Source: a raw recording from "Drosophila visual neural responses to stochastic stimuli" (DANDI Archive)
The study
The authors alter ion channel expression in single cell types of the Drosophila motion-detection circuit and ask how input timing relates to speed tuning. T4 (light edges) and T5 (dark edges) are direction-selective; T4 receives excitation from Mi1 and Tm3 and inhibition from Mi4 and CT1.

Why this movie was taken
It is one of many recordings, collected to compare control and manipulated flies; it was not chosen for what it shows and may be uneventful. By its label (T4T5_GC6f_Mi1) it is a genetic control, Mi1 driver without manipulation, in a living female fly. Two-photon imaging (930 nm) of T4 and T5 in the optic lobe with GCaMP6f, brighter when calcium rises. Left: fluorescence, fixed contrast. Right: dF/F against each pixel's 25th percentile in this clip, from -100% (black) to +575.9% (white), so no change is dark grey. 195 frames, each averaging 4 raw frames, 0 to 59.69 s at the stated 13 Hz (the series header says 3 Hz, taken as an error); only the first 780 of 11199 raw frames. The file appears already motion-corrected; 263 raw frames were moved back, leaving black margins and possible jumps. Horizontal stripes or uniform flicker are probably stray stimulus light. Stimulus identity and times, and scale, are not stored; orientation may be rotated or mirrored.

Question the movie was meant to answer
Does calcium in T4 and T5 neurons of a control fly change during a visual stimulus session, and if so where and when?

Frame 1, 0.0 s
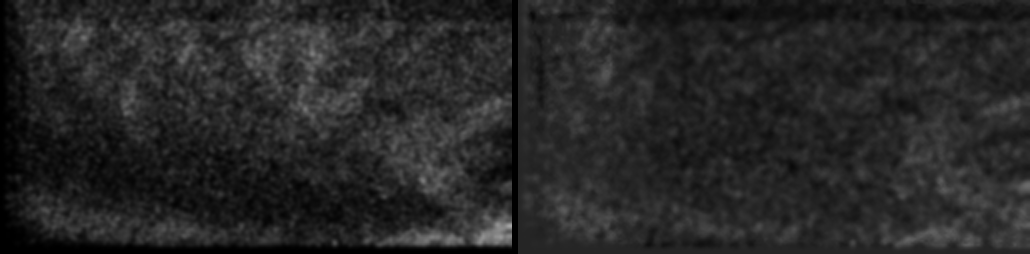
T4 and T5 neurons turn moving light and dark edges into direction signals, and in this control fly they appear close to resting calcium as the clip opens. From other work, T4 dendrites lie in medulla layer 10 and T5 dendrites in the first lobula layer; both send axons to the lobula plate, where four layers each prefer one direction. A T4 cell compares fast excitation from Mi1 and Tm3 with spatially offset inhibition from Mi4 and CT1, so the timing of these inputs should help set its preferred edge speed. The study tests that idea by altering channels in single input types; here Mi1 is unmanipulated, so the recording shows the intact circuit. When T4 or T5 depolarizes, calcium enters through voltage-gated channels and GCaMP6f brightens, outlasting the voltage change by some hundreds of milliseconds.

The labelled neurites give weak, patchy fluorescence, with a brighter strip along one edge of the neuropil and oblique strands near one corner, probably bundled processes or terminals; the layers cannot be assigned with confidence. Most of the tissue sits near its own baseline, while the strands and parts of the margin are modestly above it. That could be mild activity or slight tissue displacement, and one frame cannot separate them.

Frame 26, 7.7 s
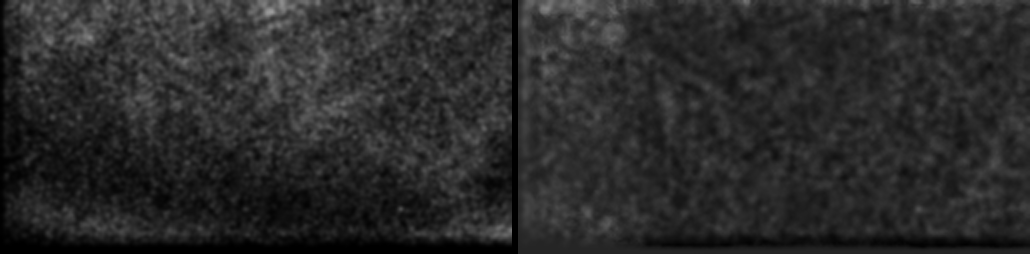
T4 and T5 show no field-wide calcium response in these first seconds; most neurites stay near their own baseline. The one candidate is a cluster of patchy processes, probably dendrites or axon terminals, which is brighter from about 1.2 to 3.7 s and then fades unevenly until it barely stands out at 7.7 s. GCaMP6f usually decays within about a second, so a fade this slow would need repeated or sustained excitation rather than one passing edge. A local response would fit T4 and T5, whose small receptive fields map visual space point by point.

Brain movement explains it at least as well: the cluster and the tissue margin shift together between moments, the corner strands fade and partly return, and the cluster's dF/F rise is slight. Tissue moving through the focal plane would do this without calcium entry. The strands' elevation at 0 s, left open earlier, now looks more like displacement than activity.

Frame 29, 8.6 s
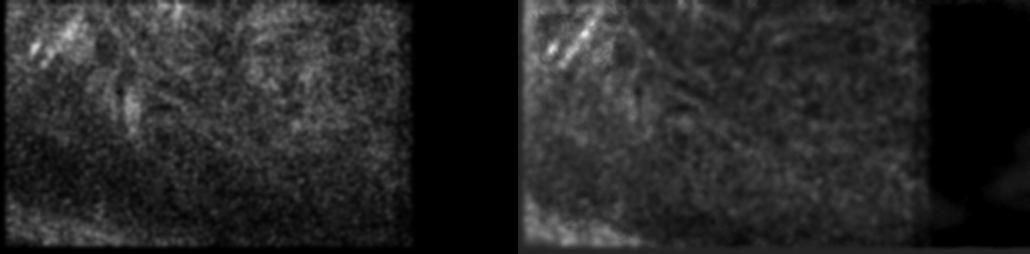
T4 and T5 probably begin a local calcium response here: the corner neurites brighten while most of the neuropil stays near baseline. At 8.0 s the corner is still a diffuse patch; by 8.3 s it has resolved into crisp oblique strands, and its signal keeps growing at 8.6 s, to about 0.8 above baseline. The neuropil margin brightens at the end nearest the strands. In a fly of this dataset with altered Tm3, arbors, their fibres and a similar margin light up together at this same recording time, and in several flies stray stimulus light starts to rise around now. A light edge entering part of the visual field, exciting T4 cells and their axons, would explain this, though the stimulus itself is not recorded.

A wide strip also empties at 8.6 s, but the remaining neurites lie in register with the frames before. The shift is therefore more likely an error of the stored motion correction than a brain movement carrying new tissue into focus. A small depth change could still add to the sharpening.

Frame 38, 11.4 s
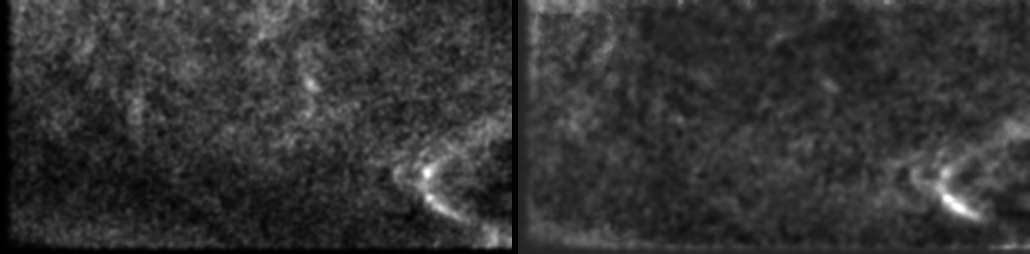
The local T4 or T5 response in the corner strands peaks and subsides, and a second, stronger one begins on the opposite side of the field. The strands reach about 1.1 above baseline at 9.8 s and fall to less than half of that by 10.8 s. This rise and fall over about three seconds is slower than one GCaMP6f transient, so neurites are probably excited one after another. The correction jump ends between 9.8 and 10.2 s without moving the neurites out of register, so it does not explain the fade.

A hooked, strongly fluorescent band wrapping a dim gap appears at 11.4 s, where 11.1 s held only diffuse texture. GCaMP6f can rise this fast, and in another control fly arbors and curved fibres are brightening at this same time. The hook is therefore probably a group of T4 arbors and axons newly excited by the stimulus, curving around unlabelled tissue.

A small pair of spots among mid-field neurites is distinct at 10.5 s and weaker at 11.4 s; they may be active terminals or dendrites.

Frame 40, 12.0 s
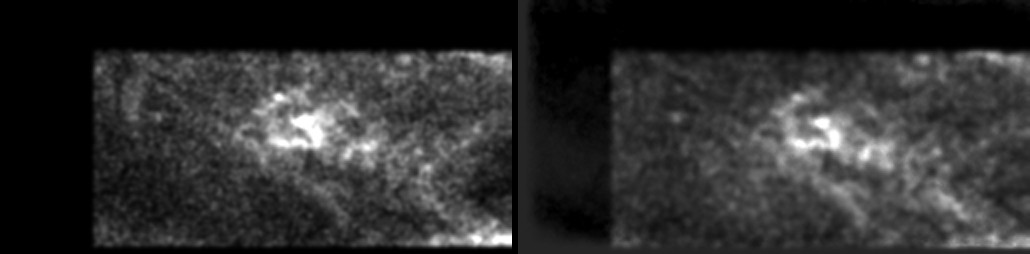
T4 and T5 now give a strong calcium response, which travels from the far margin into mid-field. The hooked band of 11.4 s is followed by a patchy bright band beside it at 11.7 s, cut off where averaged frames disagree in position, and at 12.0 s by convoluted, intensely fluorescent profiles among the mid-field neurites, with an oblique strand beside them. The signal is not confined to this cluster: the median over the visible tissue is about 55% above its level at 4 to 8 s.

A retinotopic array swept by a moving edge would light up in this way, neighbour after neighbour. In another control fly, whose tissue landmarks stay put, similar convoluted arbors and fibres brighten at this same recording time, while stray stimulus light climbs. A light edge exciting T4 cells is therefore the likeliest cause; some of the broad rise is probably stray light and out-of-focus arbors. The abrupt change of correction makes positions uncertain here, so depth movement may contribute, but it is not needed to explain the brightening.

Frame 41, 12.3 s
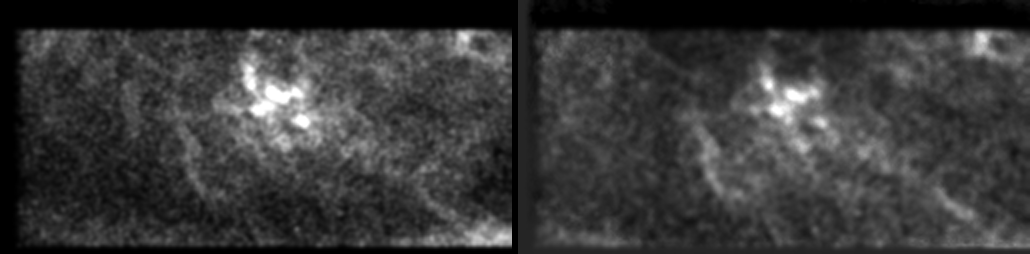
The T4 and T5 response continues to travel, and a wide territory takes part in it. The convoluted profiles give way to a few compact, separate swellings displaced further from the far margin, and the oblique strand beside them is longer. The surrounding neurites are also brighter than before: the median over the visible tissue is about 45% above its level at 4 to 8 s. As excitation passes from one column to the next, some arbors decay while their neighbours rise, so the fluorescent outlines change even when the tissue does not move.

The swellings could be T4 or T5 axon terminals or dendritic arbors and the strand their axons, but the layers cannot be assigned. A small ring with a dim centre at the far margin could be a cell body whose nucleus excludes GCaMP6f, or neurites around unlabelled tissue. The empty strip shrinks here, and a small change in depth remains possible.

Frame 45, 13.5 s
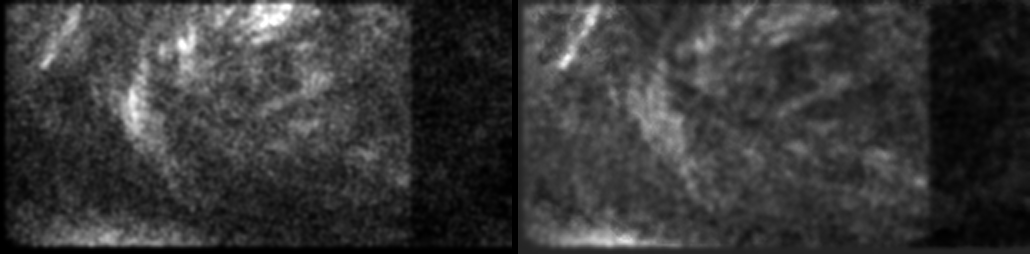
The wave of T4 and T5 activity reaches the neuropil edge and then the corner side of the field. The bright cluster moves to the edge by 12.9 s and is cut off there, while the oblique neurites beside it brighten strongly at 13.2 s and the corner strands rise from 12.6 s onward. Between 11.4 and 13.5 s the centre of the response crosses nearly half the field, about a fifth of its width per second. Individual places stay above half their peak for about 0.6 s, as expected when GCaMP6f reports a brief passing excitation.

Orderly travel of this kind fits a moving edge crossing the receptive fields of retinotopically arranged cells. The part of the margin nearest the strands brightens with them, so it probably contains T4 or T5 neurites too. Two closely parallel fibres at 13.2 s may be a bundle of axons carrying the response, or one neurite doubled by averaging slightly displaced frames.

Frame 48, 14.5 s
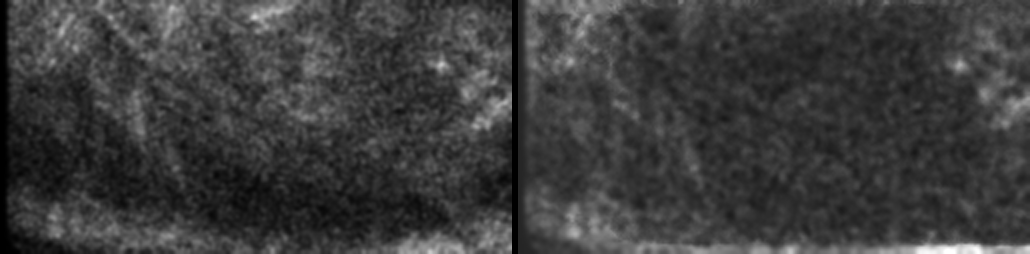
The T4 and T5 response dies away over about a second, and most neurites return toward baseline. The bright profiles at the neuropil edge shrink and dim from 13.8 to 14.5 s, the oblique neurites fade with them, and the corner strands are last, still near 0.9 above baseline at 13.8 s and then falling. This decline suits GCaMP6f decay after the stimulus has passed. The floor of the signal does not return fully, because the dimmest tissue stays brighter than in the first seconds, as in other flies of this dataset at this time; that is probably steady stray light from a brightened display.

A compact spot and a group of patchy profiles, probably T4 or T5 terminals or dendrites, now stand about 1.1 above baseline at the far margin. When they began is hidden by the empty strip at 13.8 s and the mixed average at 14.2 s. Short parallel lines beside the curved band at 13.8 s are probably one neurite repeated by averaging displaced frames.

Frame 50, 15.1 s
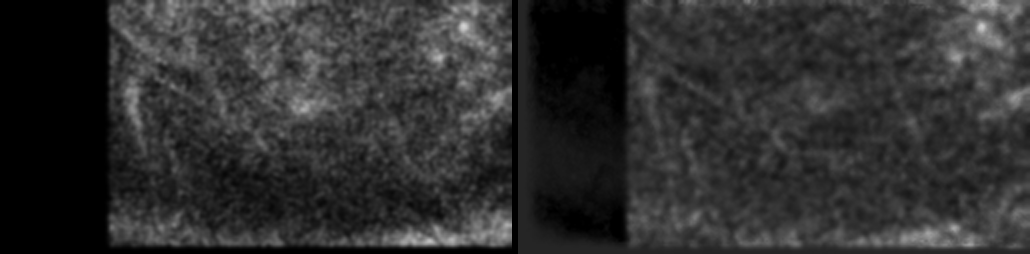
After the travelling response, most T4 and T5 neurites are quiet, but the profiles at the far margin keep gaining signal. They rise from about 1.1 above baseline at 14.5 s to 1.9 at 15.1 s, as one compact spot weakens and a stronger one appears beside it. Sustained excitation of local T4 or T5 arbors could do this, since a single GCaMP6f transient would already be fading. The display is probably steadily bright at this stage, judging by stray light in other flies, so this would not be a response to the edge itself.

The displaced strip empties again at 14.8 to 15.1 s, yet the curved band and the other neurites keep their places and their texture. The jump is therefore probably an error of the stored correction, not a lurch of the brain to another depth. A thin, straight neurite and a shorter segment along its line become clearer by 15.1 s, probably an axon or small bundle with only modest signal change.

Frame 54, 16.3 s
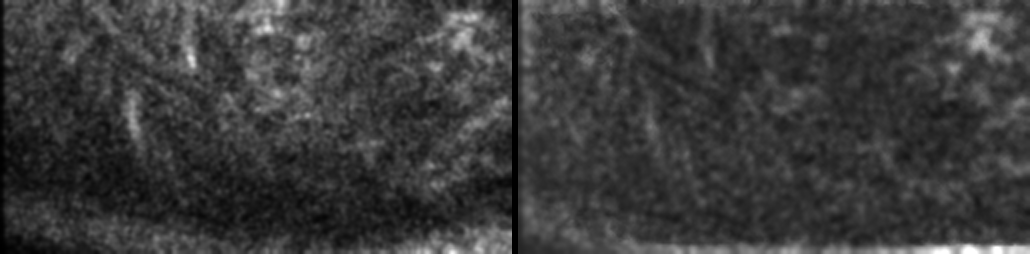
T4 and T5 stay quiet over most of the field while the profiles at the far margin hold a sustained signal, near 1.9 to 2.3 above baseline from 15.4 to 16.3 s. They persist with and without the empty strip, which ends by 16.3 s, so the correction jump does not create them. Continuous or repeated excitation of these arbors under a steadily bright display would fit; dense labelling alone would not, because the same place was much dimmer before 14 s, although a slow depth change could still contribute.

The rest of the tissue keeps the same pattern of neurites through the jump. The mid-field patch and the thin, straight neurite fade by 15.7 s, which could be mild calcium decay or a slight depth drift. A short segment of neurite, probably part of an axon, shows at 15.4 s, nearly vanishes, then returns by 16.0 s and is crisp at 16.3 s with only a slight dF/F rise, as expected from refocusing.

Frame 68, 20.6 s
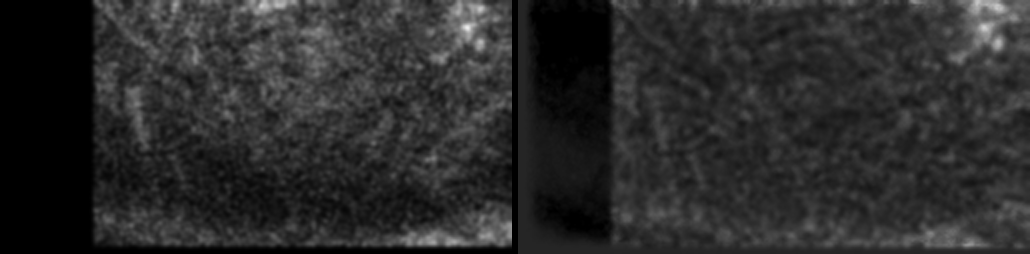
Two small groups of T4 or T5 neurites beside the short segments show a brief local rise, the clearest local event since the travelling response. One climbs from about 0.6 above baseline at 17.8 s to 1.5 at 18.5 s and is back near 0.3 by 20.3 s; the other peaks at 18.5 s and has halved by 19.1 s. The brain stays in register from 17.2 to 20.0 s, so sideways movement is not the cause. Brief excitation read out by GCaMP6f would suit this. However, another control fly shows nothing at this time, when the display is probably steadily bright, so it cannot be called a visual response. Oblique strands sharpen as the patches fade, and a slight depth change remains possible.

The far-margin profiles hold at about 1.7 to 2.3 above baseline to 20.6 s, through further correction jumps around 16.9 and 20.3 to 20.6 s. Such persistence suggests sustained activity, or arbors held near focus.

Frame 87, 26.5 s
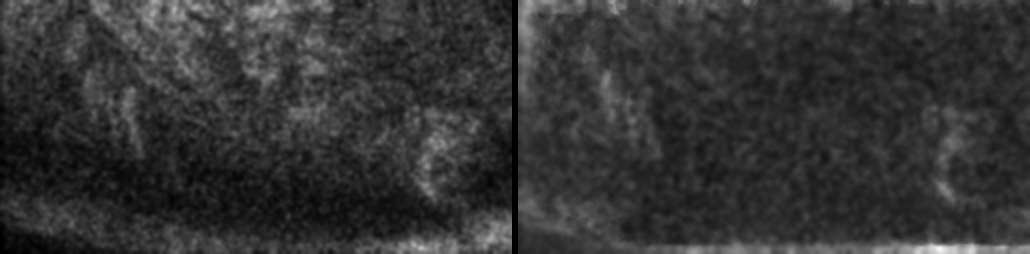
T4 and T5 give a second travelling calcium response, brief and weaker than the first. Between 23.7 and 24.9 s strongly fluorescent, branched profiles appear between the far margin and mid-field, move to the neuropil edge and fade, largely gone by 25.5 s. The response crosses about a quarter of the field in 1.2 s, in the same direction and at about the same speed as the one at 11.4 to 13.5 s. Other flies of this dataset also respond near this time, as their stray stimulus light falls. A dark edge moving in the same direction, exciting T5 cells, is the likeliest cause; cell type is inferred, since both are labelled.

The far-margin profiles weaken from 20.9 s and no longer stand out by 24.6 s, declining with the light. The displacement from 22.2 to 23.7 s leaves the neurites in register, but at 24.0 to 24.3 s the tissue is slightly offset, so movement adds some uncertainty. A thin neurite crisp at 25.2 to 25.5 s may be an axon in the wake of the response, and a faint hooked outline recalls 11.4 s.

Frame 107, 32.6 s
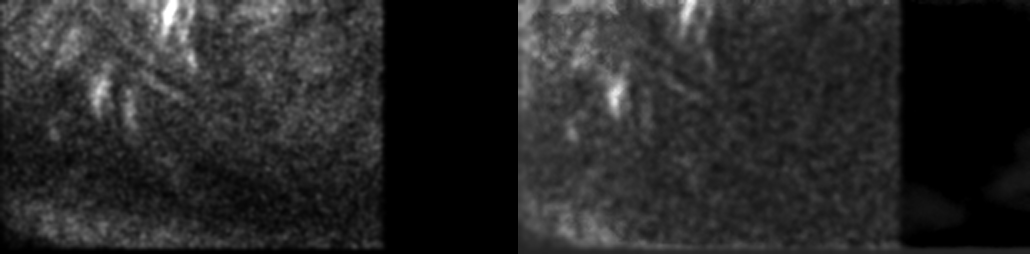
T4 and T5 stay near baseline for about five seconds, and then the corner strands open a new response. The tissue lies close to its starting position from 26.5 to 31.7 s while the hooked outline loses its form, leaving a diffuse patch that waxes and wanes weakly. At 29.5 s dark streaks lie beside bright ones in dF/F, as expected when neurites move slightly off their baseline positions. The dimmest tissue has also returned to its early level, as in other flies, where the display is probably dark.

The strands jump from about 0.2 above baseline at 31.4 s to 0.9 at 31.7 s and 1.2 at 32.0 s. By 32.6 s a compact profile among the short neurite segments and others at the neuropil edge brighten strongly, while a neighbouring segment barely rises. Such selectivity suits local excitation of T4 or T5 arbors, and in other flies of this dataset arbors and fibres also brighten around 32.3 s as the light begins to rise. The wide strip that empties at 32.6 s leaves the remaining neurites in register, so new depth is not needed.

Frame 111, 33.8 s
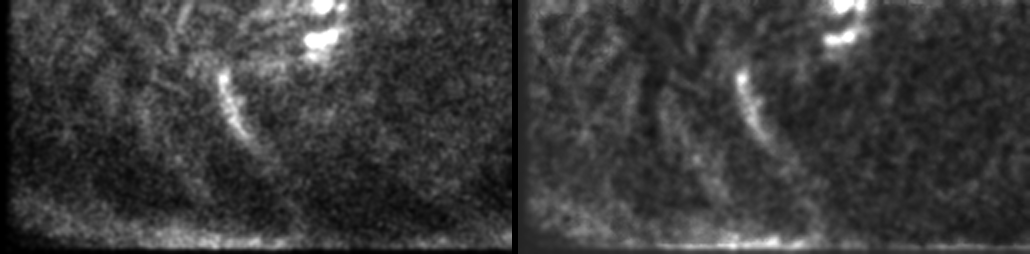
The T4 and T5 response spreads from the corner side into mid-field, opposite in direction to the sweep at 11.4 to 13.5 s. The compact profile that rose at 32.6 s dims over about a second, at the pace of GCaMP6f decay, while brightness passes to a crooked process at 33.2 s and to a long, thick neurite at 33.5 and 33.8 s, probably an axon or bundle. Intense, compact bodies appear at the neuropil edge at 33.5 s and further in at 33.8 s; they could be swollen terminals or dense arbors. The nearby part of the tissue margin brightens strongly as well.

The curved band and its neighbours hold their places to 33.5 s, even as the empty strip narrows and closes, and a small sideways offset appears only at 33.8 s. Sequential excitation along a retinotopic array therefore fits better than depth passing through focus. In other flies, including another control, arbors brighten at this same time as stray light rises, consistent with a light edge driving T4.

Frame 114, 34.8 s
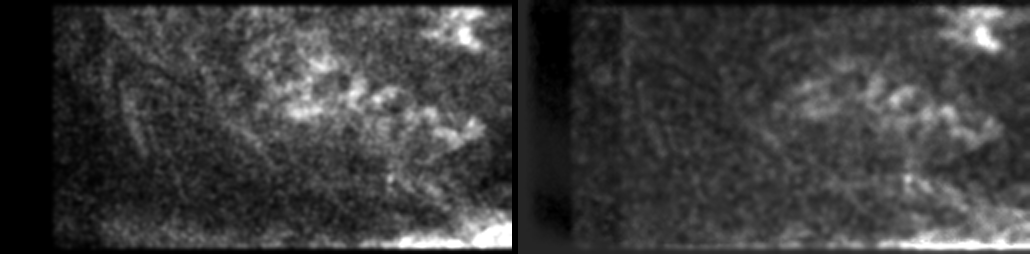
T4 and T5 reach the peak of a response that rivals the first one, and it keeps travelling toward the far margin. The compact bodies merge into a larger mass by 34.2 s, open into patches around a dark gap at 34.5 s and become a chain of convoluted profiles across the neuropil by 34.8 s. From 32.6 to 34.8 s the centre of brightness moves over about two-fifths of the field, again near a fifth of its width per second, but opposite to the first sweep. The median over the visible tissue is about 45 to 50% above its quiet level.

The curved band and other fixed neurites stay in register throughout, with no more than a slight offset, so the changing outlines probably reflect successive columns of T4 or T5 arbors being excited. The chain resembles the 12.0 s profiles; probably much the same territory responds to both directions, although opposite directions should engage different subtypes. The thick neurite is thinner and knobbly at 34.2 s with a fine tail to the margin, and is lost by 34.5 s, as expected if its calcium has decayed.

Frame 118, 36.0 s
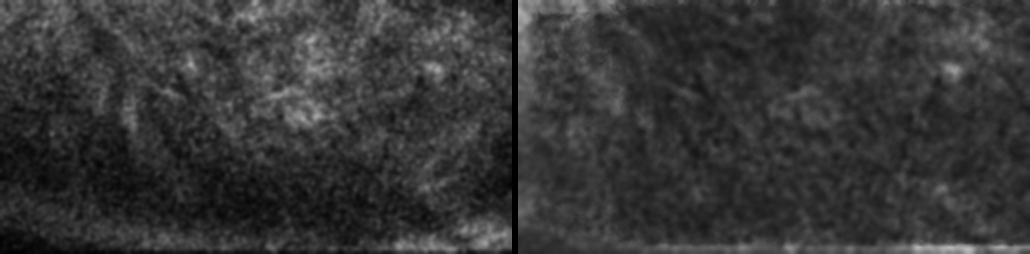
The travelling T4 and T5 response reaches the far margin and dies out. Most of the chain has faded by 35.1 s, leaving its leading end near the far margin, which dims by 35.4 s and is mostly gone by 35.7 s. Loss of signal from the trailing side first, with decay over about half a second, suits GCaMP6f after an edge has passed. The neurites left behind keep the same pattern and position, whether or not the strip is empty, so the response ends without evidence of a change in depth.

By 36.0 s the field is covered again and most arbors are near baseline, apart from a modest, widespread elevation that is partly stray light from a bright display. A compact spot at the far margin rises from about 0.9 above baseline at 35.4 s to 1.7 at 35.7 s and stands out at 36.0 s; it could be an active terminal. The diffuse dF/F rise in the refilled corner is doubtful, since that region's baseline includes empty frames.

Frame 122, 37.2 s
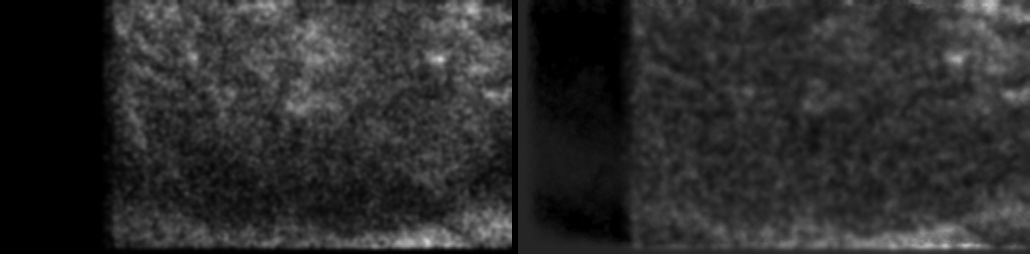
T4 and T5 show no further travelling response while the display is probably steadily bright, but one small site at the far margin stays active or strongly labelled. The compact spot noted at 36.0 s fluctuates between about 1.2 and 2.0 above baseline from 36.3 to 37.2 s, changing from round to slightly elongated. It is probably a terminal or a neurite cut in cross-section. It lies near the profiles that stayed bright from 14.5 to 22 s, which also followed a rise in light, so sustained excitation is possible; without a clear decay, labelling held in focus is an alternative.

The mid-field patch of neurites dims during these frames, which could be GCaMP6f decaying after the earlier response. A short segment beside it is lost by 36.3 s and a faint fibre toward the margin shows only at about 36.3 to 36.6 s, so slight depth drift may contribute. When a wide strip empties at 37.2 s, the same neurites remain in place within a small offset, so this is probably another correction error and not a brain lurch.

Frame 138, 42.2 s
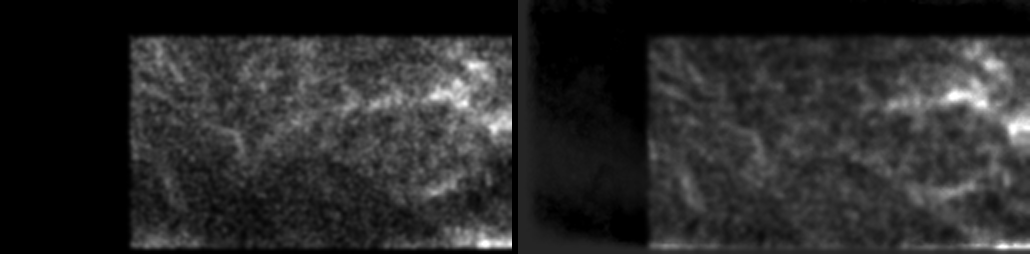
T4 or T5 neurites near the far margin develop an intense, sustained signal, while the rest of the field stays comparatively quiet. The compact spot rises from about 2.1 above baseline at 38.8 s to 3.6 at 39.4 s, broadens into a bright mass by 39.7 s and becomes a patchy band by 40.6 s. Its core is still bright at 42.2 s. Unlike the waves at 11.4 to 13.5 and 32.6 to 35.4 s, it does not travel, and other flies of this dataset show no matching response at this time. Repeated local excitation under a steadily bright display could sustain it.

The alternative is slow movement. From 40.0 to 42.2 s a correction along a second axis grows smoothly, the tissue is slightly offset, and new outlines appear, including a strand that helps enclose a dimmer area by 42.2 s. Yet the main rise precedes most of that shift, and much of the neurite pattern stays recognisable. Activity and a modest depth change cannot be separated here. Two oblique neurites, probably axons, are sharp at 38.2 s with little dF/F rise.

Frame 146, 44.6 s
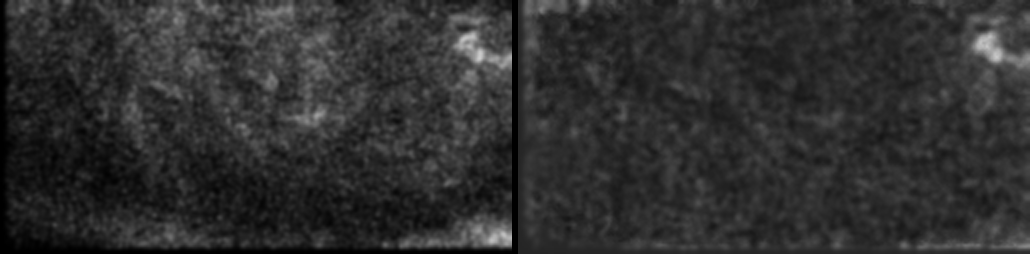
The sustained signal near the far margin fades slowly, and most T4 and T5 neurites return to near baseline. The band's core is intense at 42.5 s, narrows by 43.1 s, weakens by 43.7 s and is lost by 44.3 s. A decline over nearly two seconds is slower than a single GCaMP6f decay, so excitation would have to subside gradually. The shift along the second axis relaxes over the same seconds, the strand completing the partial enclosure breaks up, and the bent mid-field neurite, recognisable to 43.7 s, disappears. Slow tissue movement and falling activity therefore remain equally plausible for this band.

The large sideways displacement ends by 44.6 s with the neurites still in register, as at earlier correction jumps. Two neighbouring spots outlast the core, join into an oblique streak by 44.3 s and form a compact profile with a short tail at 44.6 s. They are probably terminals or neurites of T4 or T5, either still active or densely labelled.

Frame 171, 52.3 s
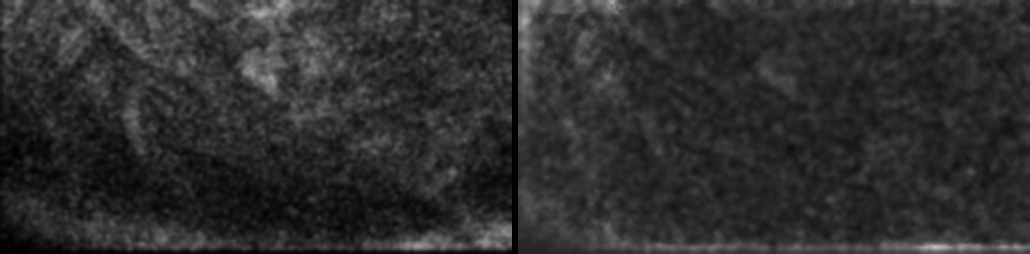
T4 and T5 give another travelling calcium response, which crosses a nearly still brain. From 44.9 s small profiles light up at the neuropil edge, a thick, curved neurite follows at 45.5 to 46.2 s, and at 46.2 to 46.5 s a large branched arbor blazes in mid-field. Activity then passes to convoluted profiles nearer the far margin at 46.8 to 47.1 s and is gone by about 48 s. The median over the whole tissue is up about a third at 46.8 s. The wave runs toward the far margin, the direction seen at 32.6 to 35.4 s, and opposite to the one at 23.7 to 24.9 s. Other flies of this dataset respond around 46 to 47 s too, as their stray light falls, so a dark edge driving T5 is the likeliest cause. Fixed neurites stay in register apart from a small offset at 46.2 s.

A mid-field cluster, perhaps T4 or T5 arbors, then rises to about 0.9 above baseline at 50.2 to 50.5 s and falls to 0.3 by 51.4 s. Mild local excitation fits, but its changing outline leaves small depth shifts possible.

